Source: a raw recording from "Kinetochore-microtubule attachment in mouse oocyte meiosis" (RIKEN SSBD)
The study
The authors ask how the stability of kinetochore-microtubule attachments is regulated in space and time during meiosis I in mouse oocytes, considering Aurora B/C kinase and the phosphatase PP2A with its different regulatory subunits.

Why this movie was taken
It is one of several recordings of oocytes expressing PP2A regulatory subunits (PR72, B55, B56), each fused to three mEGFPs. Here the subunit is PR72 according to the record; the file name calls it B2alpha. No drug or other treatment is stated. Left panel: fluorescence, with the fusion in green and H2B-mCherry (chromosomes) in magenta, a maximum projection of 17 confocal planes 1.5 µm apart, so depth is lost. Right panel: transmitted light, middle plane only. Field 30 µm, 0.068 µm per pixel; 60 frames about 15 min apart, 0 to 886.9 min. The meiotic stage at the first frame is not recorded. Contrast is fixed per channel for this movie alone, so a weak channel may show mostly background; images are smoothed (gamma 0.8) and bleaching is uncorrected. Whole-field jumps are probably the microscope re-centring. One frame is missing and black.

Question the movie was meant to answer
Where is the PR72 fusion in the oocyte relative to the chromosomes, and does its distribution change over time?

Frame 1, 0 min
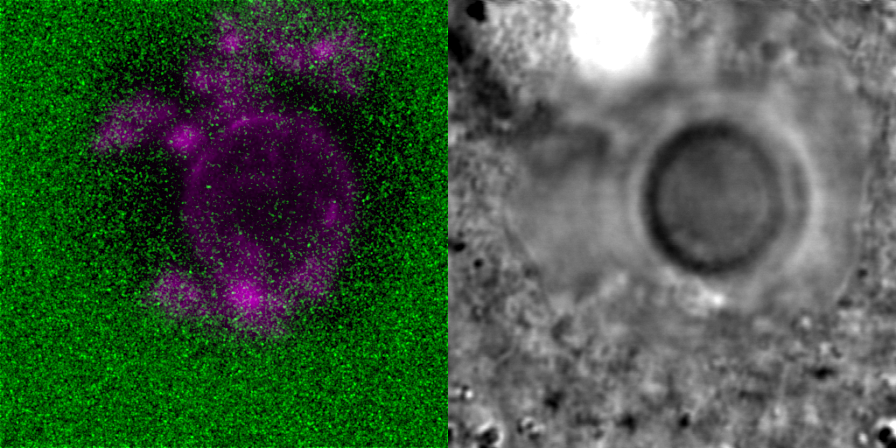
This is a mouse oocyte still arrested in prophase I, its germinal vesicle (the large nucleus) intact. The transmitted image shows a smooth nucleoplasm about 20 to 25 µm across, bounded from granular cytoplasm and holding one dense, round nucleolus of about 10 µm. H2B-mCherry marks chromatin wrapped around that nucleolus as a thin shell, with diffuse clumps reaching into the nucleoplasm. The brighter knots are probably chromocentres, where pericentromeric heterochromatin gathers, and no individual bivalents have condensed yet.

The PR72 fusion is cytoplasmic and largely kept out of the nucleus: its signal drops around the chromatin, and the few specks there look like noise or cytoplasm above and below, added by the projection. The cytoplasmic signal is itself grainy, so expression may be low.

In oocytes that resume meiosis, Cdk1 activation breaks down the envelope, chromosomes condense and a spindle assembles over hours. Aurora B/C then destabilises kinetochore-microtubule attachments, while PP2A opposes it, directed by its regulatory subunits; B56 is known to act at kinetochores. The movie asks whether PR72 also gathers on chromosomes. For now the envelope probably separates the two, so the informative test comes if it breaks down.

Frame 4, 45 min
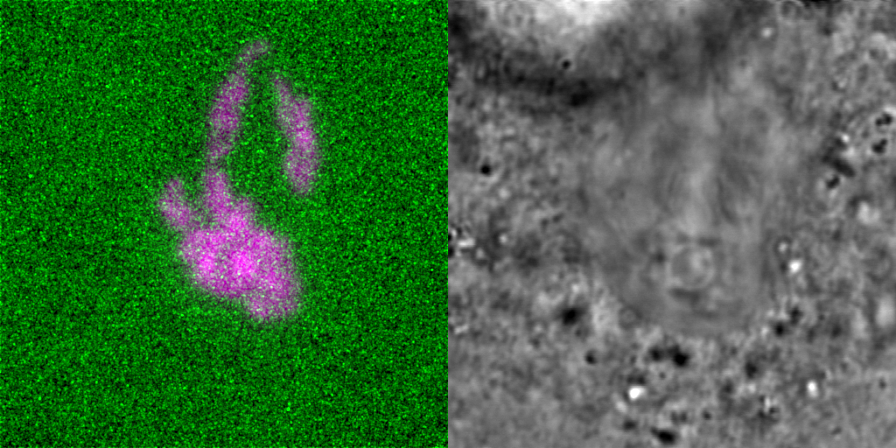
The oocyte has resumed meiosis: its germinal vesicle broke down between 30 and 45 min. At 30 min the envelope still formed a sharp outline, the nucleolus was intact and PR72 was still kept out. By 45 min both structures are gone, leaving a clear, granule-poor area that organelles have not yet refilled, and a ring of about 3 µm that may be a nucleolar remnant. Cdk1 activity probably drove this, phosphorylating lamins, pore proteins and nucleolar components.

Freed from the nucleolar surface, the chromatin has compacted: H2B-mCherry now marks a brighter mass about 8 µm across with several elongated arms, probably condensing bivalents not yet individually resolved.

PR72 has flooded the former nuclear space, showing that the envelope was the barrier to this large fusion. Its signal is now nearly even, with no visible enrichment on chromatin, so access alone does not concentrate it there. Faint kinetochore binding could still be hidden by the noisy cytoplasmic signal.

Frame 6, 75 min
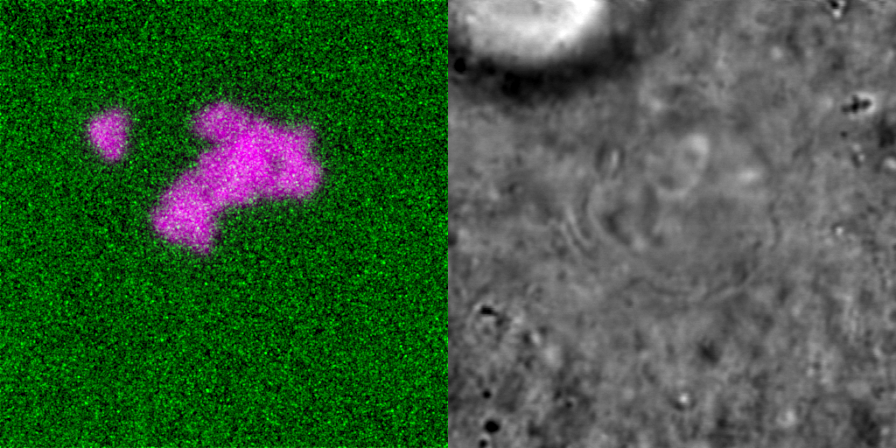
The oocyte is condensing its chromosomes further, and they are starting to rearrange in early prometaphase I. Two chromatin arms about 8 to 9 µm long at 45 min became ovals of about 5 µm by 60 min. By 75 min one compact body of about 3.5 µm lies apart from the rest, probably a bivalent, while the main mass has become brighter in H2B-mCherry and spread into a bent group about 11 µm long. Condensin probably drives the shortening, and early microtubules may be moving the chromosomes, but no spindle is labelled. Fifteen-minute sampling and projection prevent following each arm.

Around the chromosomes, the clear area gained a wrinkled outline by 60 min and then concentric fine arcs, possibly remnant membranes or ER gathering around the forming spindle.

PR72 shows no clear kinetochore-like foci or chromosome-wide enrichment. Its signal is dimmer beside the chromosomes, but also far from them, so bleaching or a focus shift could explain this as readily as local depletion.

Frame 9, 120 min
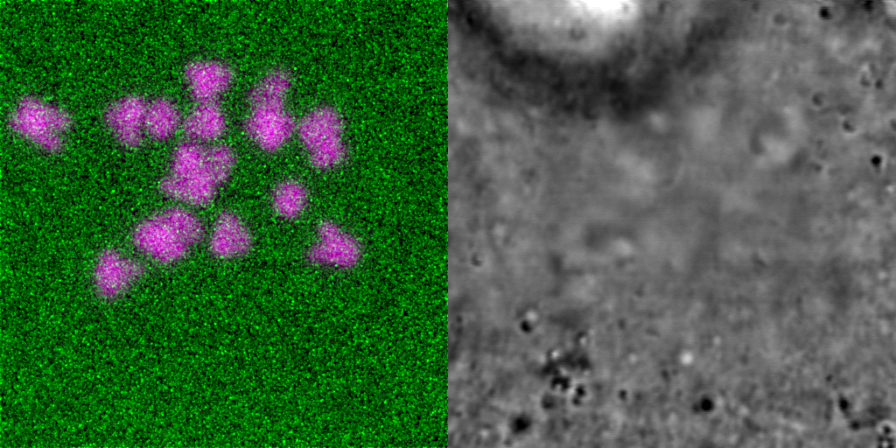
The oocyte is individualising its chromosomes in prometaphase I. The bent mass loosens into a lobed chain by 90 min, sheds bodies around its edges by 105 min, and by 120 min has become about a dozen compact H2B-mCherry bodies, mostly 2 to 4 µm long. These are probably bivalents: the mouse has 20, so the larger ones must hold several or overlap in projection. The set now spans about 23 µm, up from about 16 µm at 75 min, so the chromosomes have been pushed apart as well as condensed. In other mouse oocytes, a growing microtubule ball carries chromosomes toward its surface before they form a belt. That probably explains the spreading, though no belt or spindle axis is visible yet.

The arcs around the chromosomes had gone by 90 min, so the surrounding membranes may have dispersed or left the focal plane.

PR72 remains diffuse, without kinetochore-like pairs of foci. The chromosomes look paler probably because less H2B overlaps in projection, rather than because PR72 is recruited.

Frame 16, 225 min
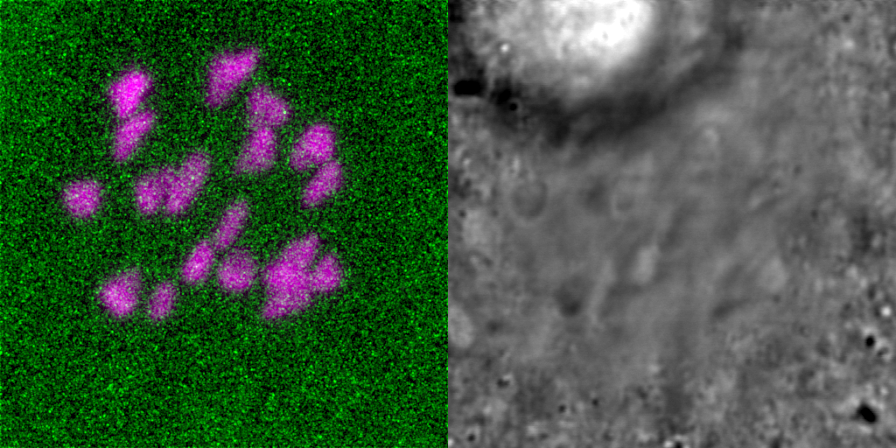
The oocyte's microtubules are probably becoming a bipolar spindle that pulls on the bivalents. By 150 min the chromosomes have separated into about 19 compact H2B-mCherry bodies, close to the expected 20 bivalents. Many lie in an arc around a sparser centre, which supports their having been carried toward the surface of a microtubule ball.

From 180 min some bivalents lengthen, and by 225 min many share one oblique orientation. The slimmest measure about 4 by 2 µm, against rounder bodies of about 2.5 µm at 150 min. Transmitted light shows streaks and elongated clear bodies, probably bivalents, along the same direction. Tension on opposing homologous kinetochores probably causes this, though rotation into view could contribute and attachments are not labelled. The bivalents remain scattered over about 19 µm, so they have not congressed into a metaphase plate.

PR72 stays diffuse, without kinetochore-like foci. Its signal is weaker around the chromosomes by 225 min, but the dim area extends beyond them, so spindle exclusion remains only a possibility.

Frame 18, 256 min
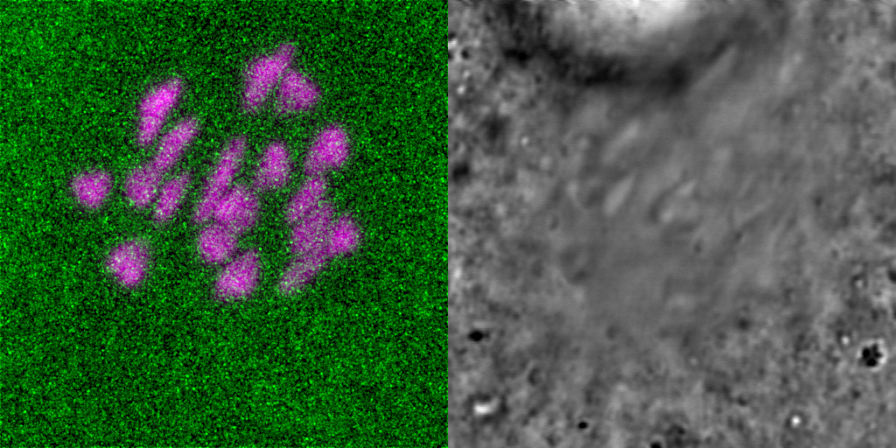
The oocyte's bivalents are coming under stronger, better aligned pulling forces, probably as the spindle becomes more bipolar. More of them are now slim and parallel to the oblique axis seen at 225 min. The longest H2B-mCherry body reaches about 6 by 1.5 µm, though it could be two bivalents overlapping end to end. Transmitted light agrees: several narrow clear bodies lie along the same axis in the granule-poor zone, where the spindle probably excludes organelles.

Stretching is uneven. Several bivalents, including two at the edge of the group, remain round and about 2.5 to 3 µm across, so they may lack opposing attachments or be seen end-on. The group still spans about 19 by 17 µm with no plate, so alignment and tension are running ahead of congression.

PR72 remains diffuse, with only noise-like specks over the chromosomes. It is still somewhat weaker among them than in the outlying cytoplasm, which keeps partial spindle exclusion possible but gives no sign of kinetochore recruitment as tension probably rises.

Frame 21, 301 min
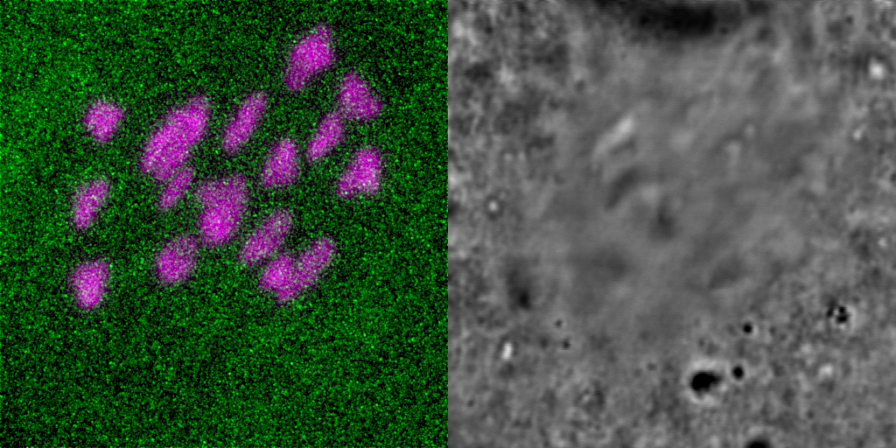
The oocyte's spindle is probably lengthening and spreading bivalents along its axis instead of gathering them at its middle. The H2B-mCherry bodies keep the same oblique orientation, but along that axis the group extends from about 17 µm at 271 min to about 24 µm by 301 min, while its width stays near 19 µm. At 271 min many bivalents lay around an open centre; by 286 min some occupied it again, so they are still shifting within the group. Spindle rotation into the projection could also produce the apparent elongation.

Clear slim bodies are about 4 by 1.7 µm, and the 6 µm one at 256 min has no single slim successor, which favours two overlapping bivalents. At least one edge bivalent is still round, so tension remains uneven and no plate has formed.

PR72 stays diffuse, without kinetochore-like foci. Its dimming among the chromosomes, beside brighter outlying cytoplasm, still fits weak spindle exclusion but does not prove it.

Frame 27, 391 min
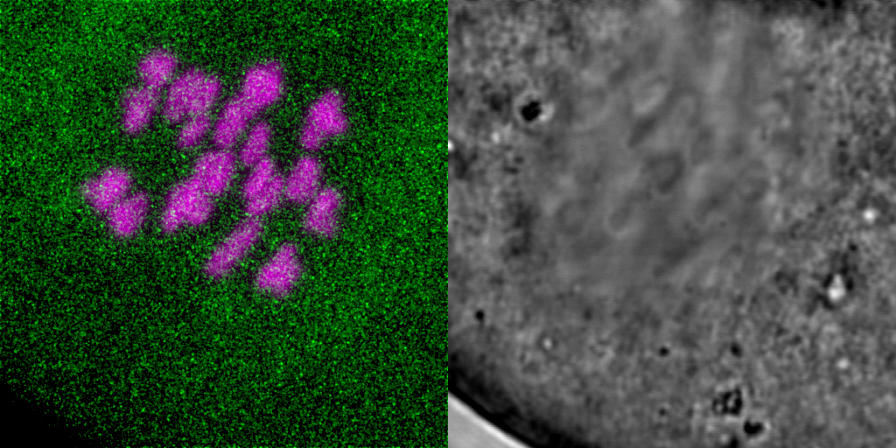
The oocyte's bivalents have begun moving toward the spindle's middle, though most are not yet in a plate. Along the oblique axis, the H2B-mCherry set shrinks from about 24 to 17 µm between 301 and 346 min, then only to about 15.5 µm by 391 min, while its width changes less, from about 19 to 17 µm. The farthest bivalent toward one pole joins a neighbour by 361 min, but this pair remains apart from the main band. Some bivalents stay slim, about 4 to 5 µm long and parallel to the axis, so spindle tilt alone is unlikely to explain the shortening. Kinetochore pulling and chromokinesin pushing probably drive it, and the slowdown suggests attachments still being corrected.

PR72 stays diffuse, without kinetochore-like foci. The field now includes the oocyte's edge, and the signal falls nearly to black outside it, so the grainy signal comes from the cytoplasm, though autofluorescence may contribute. It remains weaker among the chromosomes, which still fits partial spindle exclusion.

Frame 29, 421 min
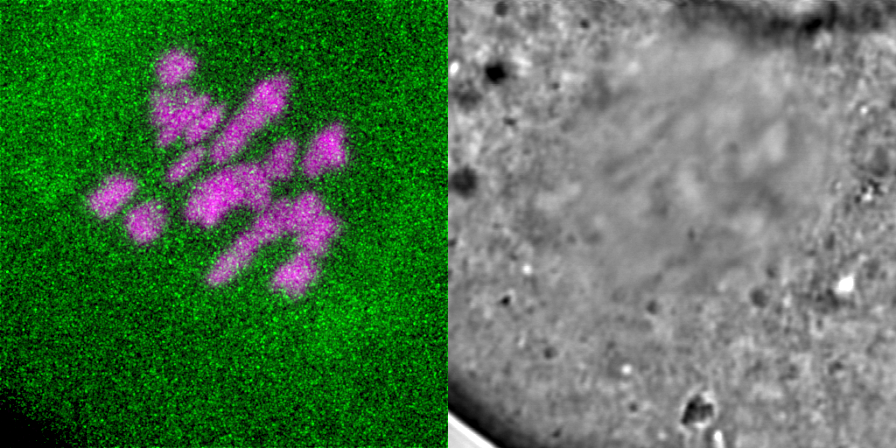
The oocyte's bivalents are still shifting along the spindle, and the set has not tightened steadily into a plate. Two bodies lagging toward one pole, about 2.5 µm apart at 391 min, sit about 4 µm apart at 406 min and return to about 3 µm by 421 min, still outside the main group. If they are the same two bivalents, this back-and-forth suggests unstable attachments being released and remade, although rotation of the spindle could also change their spacing.

By 421 min most H2B-mCherry bodies again share the oblique axis, after looking more varied at 406 min, and transmitted light shows fine streaks along it, consistent with aligned spindle fibres. Two rows reach 7 to 8 µm, probably bivalents overlapping end to end rather than single stretched ones.

PR72 forms no kinetochore-like foci. Its signal is now brighter in the cytoplasm flanking the spindle than among the chromosomes, which fits partial exclusion, but it is also dim toward the oocyte's edge, so cell thickness or focus contributes.

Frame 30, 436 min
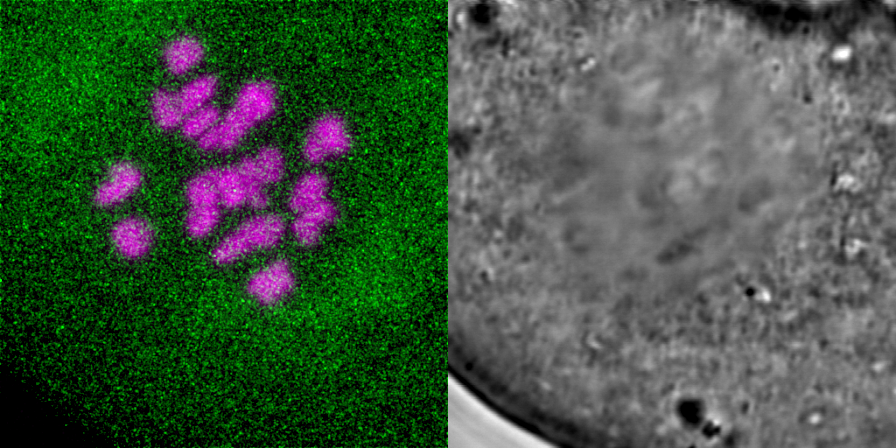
The oocyte's bivalents are still being repositioned, and no plate is recognisable in this projection, which could miss one whose axis leans into depth. The 8 µm row of 421 min has broken up into an oblique body of about 5.5 µm and a separate cluster beside it, which supports overlapping bivalents rather than one stretched chromosome. Several bodies have turned away from the shared axis or look rounder, and transmitted light shows mottled bodies where streaks ran before, so the alignment seen at 421 min is less evident from this angle.

The two bivalents lagging toward one pole are again nearly 4 µm apart and remain outside the main group. Attachments being released and remade could explain this, but a rocking spindle would also change spacing and orientation together.

PR72 gives no paired foci on the bivalents. The gaps between them look darker than the flanking cytoplasm, which continues to fit partial spindle exclusion, although the dimming also extends beyond the chromosomes on one side.

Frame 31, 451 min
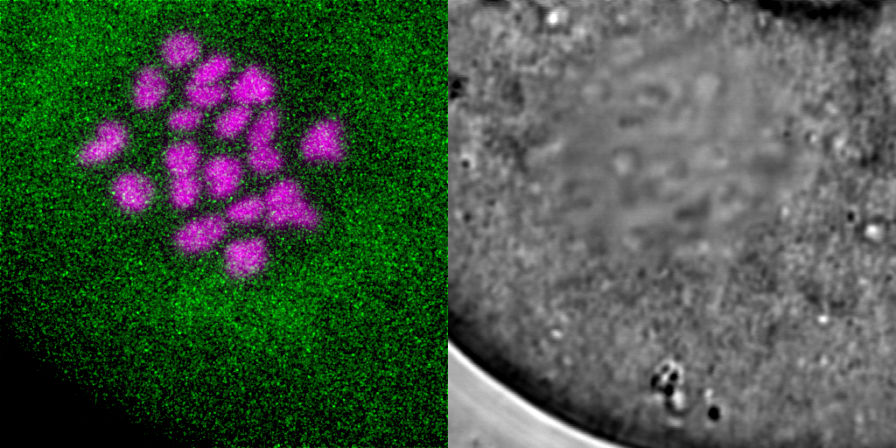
The oocyte's spindle is probably turning so that its long axis points through the imaging depth, showing its chromosomes nearly pole-on. Where several merged at 436 min, about 19 or 20 compact H2B-mCherry bodies are now distinguishable, most 2 to 3.5 µm long. They look rounder, with a median length-to-width ratio of about 1.3 against 1.5 at 436 min, and they sit in a nearly round granule-poor zone without long streaks. The 5.5 µm oblique body is replaced by two end-to-end bodies of about 3.7 and 2.7 µm, so it was probably an overlap too.

The group still spans about 18 by 17 µm, so it has not expanded. After allowing for the whole oocyte's shift, its outlying bivalents have moved around the centre in the same sense, by roughly 10 degrees. The two laggards keep their nearly 4 µm spacing. This favours whole-spindle movement over independent chromosome scattering, and a metaphase plate seen face-on would look much like this. Loss of tension could also round the bivalents.

PR72 still forms no paired kinetochore-like foci. It is clearly dimmer over the whole spindle zone, by more than a third on the chromosomes compared with cytoplasm a few micrometres outside the set, which strengthens partial spindle exclusion.

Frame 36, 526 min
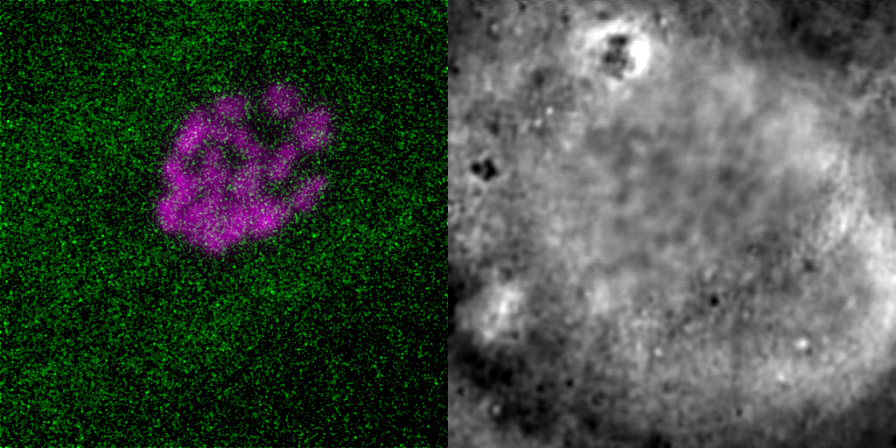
The oocyte has probably entered anaphase I, with separase cutting arm cohesin after APC/C activation so that homologues separate. Until 496 min about 20 bivalents remain, many slim again. By 511 min more than 30 smaller, dimmer H2B-mCherry bodies, many about 2 µm across, spread over about 23 by 16 µm, while their summed signal barely changes. Tilt alone would not multiply chromosomes this way. By 526 min one crowded, ring-like set about 13 by 10 µm is visible, and it holds only about half of the summed H2B-mCherry signal of 496 min. One set of homologues has therefore probably gathered near one pole while its partner left the imaged depth. Polar-body extrusion is unconfirmed; transmitted light is now blurred, suggesting a changed focal level.

This sequence fits a metaphase plate viewed nearly face-on before anaphase, its two chromosome sets overlapping in projection as they part along the imaging depth.

PR72 shows no enrichment on separating or clustered chromosomes. Up to 496 min it remains about a third dimmer over the chromosomes than just outside the spindle. Its cytoplasmic signal falls by about a quarter by 526 min, which depth, focus or bleaching explain more readily than PR72 loss.

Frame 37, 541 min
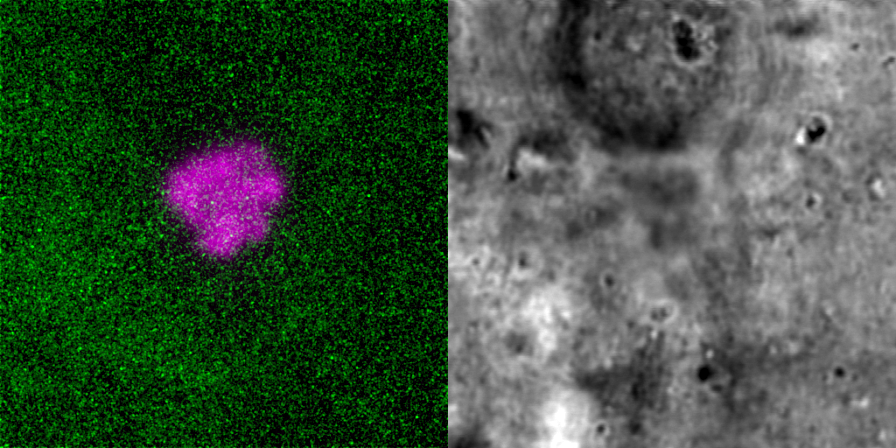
The oocyte is probably in late anaphase or telophase I, drawing separated homologues into a tight mass near one spindle pole. If the same set is in view, the H2B-mCherry ring, about 13 by 10 µm at 526 min, has closed within 15 minutes into one lobed, brighter body of about 7.5 µm, with no separate chromosomes left. Poleward pulling and chromosome clustering could do this, though viewing angle and focus also changed. The summed H2B-mCherry signal stays at about half or less of its pre-anaphase level, as expected of one homologue set, though overlap in the mass lowers the estimate.

The rounded body with a dark border beside the mass is probably the droplet that has lain next to the nucleus and then the spindle since the first frame, most likely left by injection. It is therefore not evidence of a polar body. The partner chromosome set is outside the imaged volume, so completed cytokinesis is unproven.

PR72 does not gather on the clustered chromosomes. Its cytoplasmic signal is somewhat stronger on one side again, which favours depth or focus over protein loss at 526 min.

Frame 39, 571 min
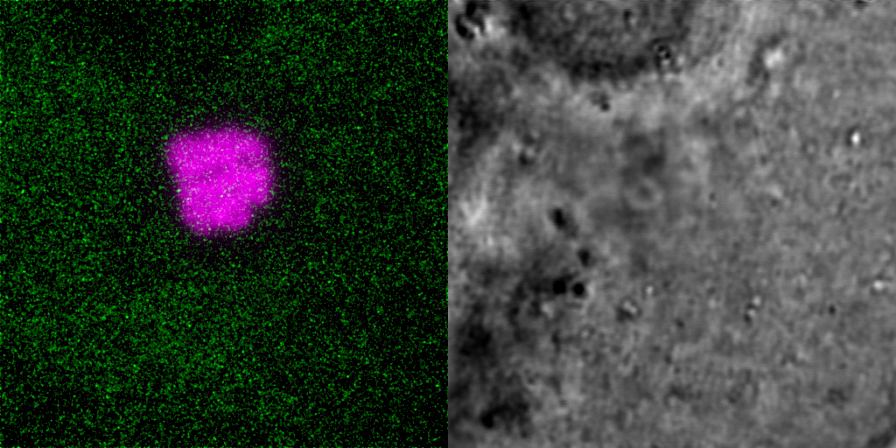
The oocyte is holding its separated chromosomes in one compact cluster, as expected in telophase I or the passage towards meiosis II. The H2B-mCherry mass shrinks from about 7.5 to 7 µm across and becomes brighter and smoother-edged. This is far slower than the collapse before 541 min, so most clustering was finished by then. Continued chromosome packing probably explains it, though focus or viewing angle could contribute. In other mouse oocytes anaphase I to interkinesis takes about 40 min, and interkinesis lasts about another 40 min (PMC6680117), so a single mass an hour after separation began is on schedule. I see no convincing nuclear envelope here.

The droplet beside the mass now lies about 3 µm from it, whereas their borders nearly met at 541 min; drift or tilt of the oocyte could do this. No partner chromosome set or polar body is in view, so extrusion remains unproven.

PR72 stays diffuse in the cytoplasm, dimmer around the cluster, with only noise-like specks over it. Completing separation has not brought visible recruitment.

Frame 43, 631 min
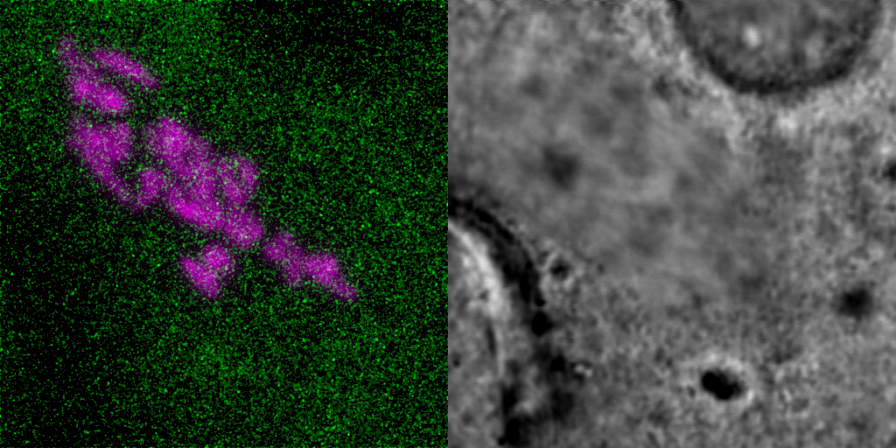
The oocyte has probably entered prometaphase II, its clustered chromosomes loosening and being drawn out along a new spindle. The H2B-mCherry mass stays about 7 to 8 µm wide until 586 min, becomes lobed by 601 min, sheds chromosomes by 616 min, and by 631 min forms a loose oblique band about 26 by 9 µm. Many arms lie along the band, within a broad, granule-poor zone, so sliding microtubules are probably pulling chromosomes along the spindle axis. In other mouse oocytes, prometaphase II chromosomes move parallel to each other and reach up to 15 µm from their centre (PMC6680117), so this spread is normal. The summed H2B-mCherry signal is about two-thirds of its pre-anaphase value even with the set dispersed, which fits one homologue set better than an undivided one, although overlap prevents a count of dyads.

A rounded, granular body has also come into view, pressed against the oocyte's dark edge, with weak PR72 signal inside it but no H2B-mCherry in the part visible. It is probably the first polar body; the smooth, dark-rimmed body on the other side of the chromosomes is still the droplet.

PR72 remains diffuse, with no foci on the dispersing chromosomes.

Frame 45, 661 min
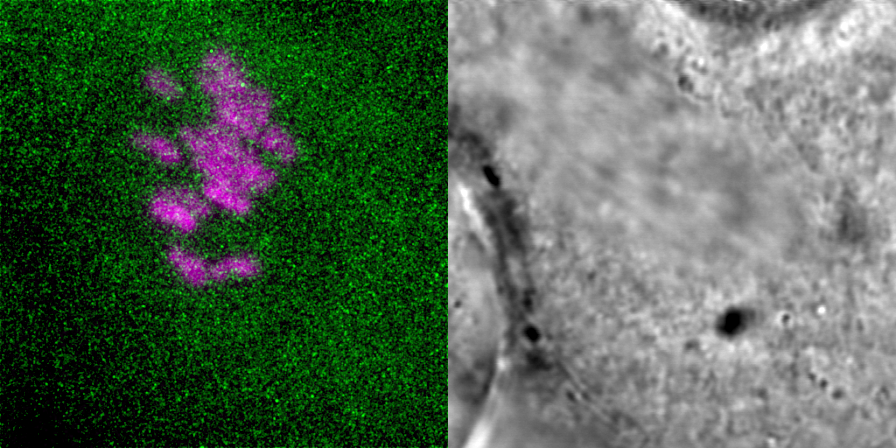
The oocyte's chromosomes are gathering back toward the spindle's middle, as expected for congression in the probable prometaphase II. Along the oblique axis, the H2B-mCherry set shortens from about 26 to 13 or 14 µm by 646 min and then holds, while across the axis it widens from about 9 to 13 µm. The granule-poor zone keeps its direction, with faint streaks along it, so whole-spindle rotation alone is unlikely to explain this; tilt in depth could still contribute. Kinetochore motors and chromokinesins probably drive the inward movement. By 661 min the compact central group has loosened, and slim bodies of about 3 µm at its edge mostly point along the axis, perhaps dyads under tension. Overlap prevents a count, and outliers remain, so no plate has formed.

The rounded body pressed against the oocyte is now better identified as the first polar body. At 646 min it contains weak PR72 signal, and a faint H2B-mCherry patch about 5 to 6 µm tall reaches into the field inside it, probably the partner chromosome set lying mostly out of view. By 661 min the body lies outside the oocyte's edge. The patch shows in one frame only, so this is probable rather than certain.

PR72 signal is brighter across much of the cytoplasm, probably through depth or focus. Even so, isolated specks over chromosomes form no paired, kinetochore-like pattern, and the gaps between chromosomes are hardly different from nearby cytoplasm.

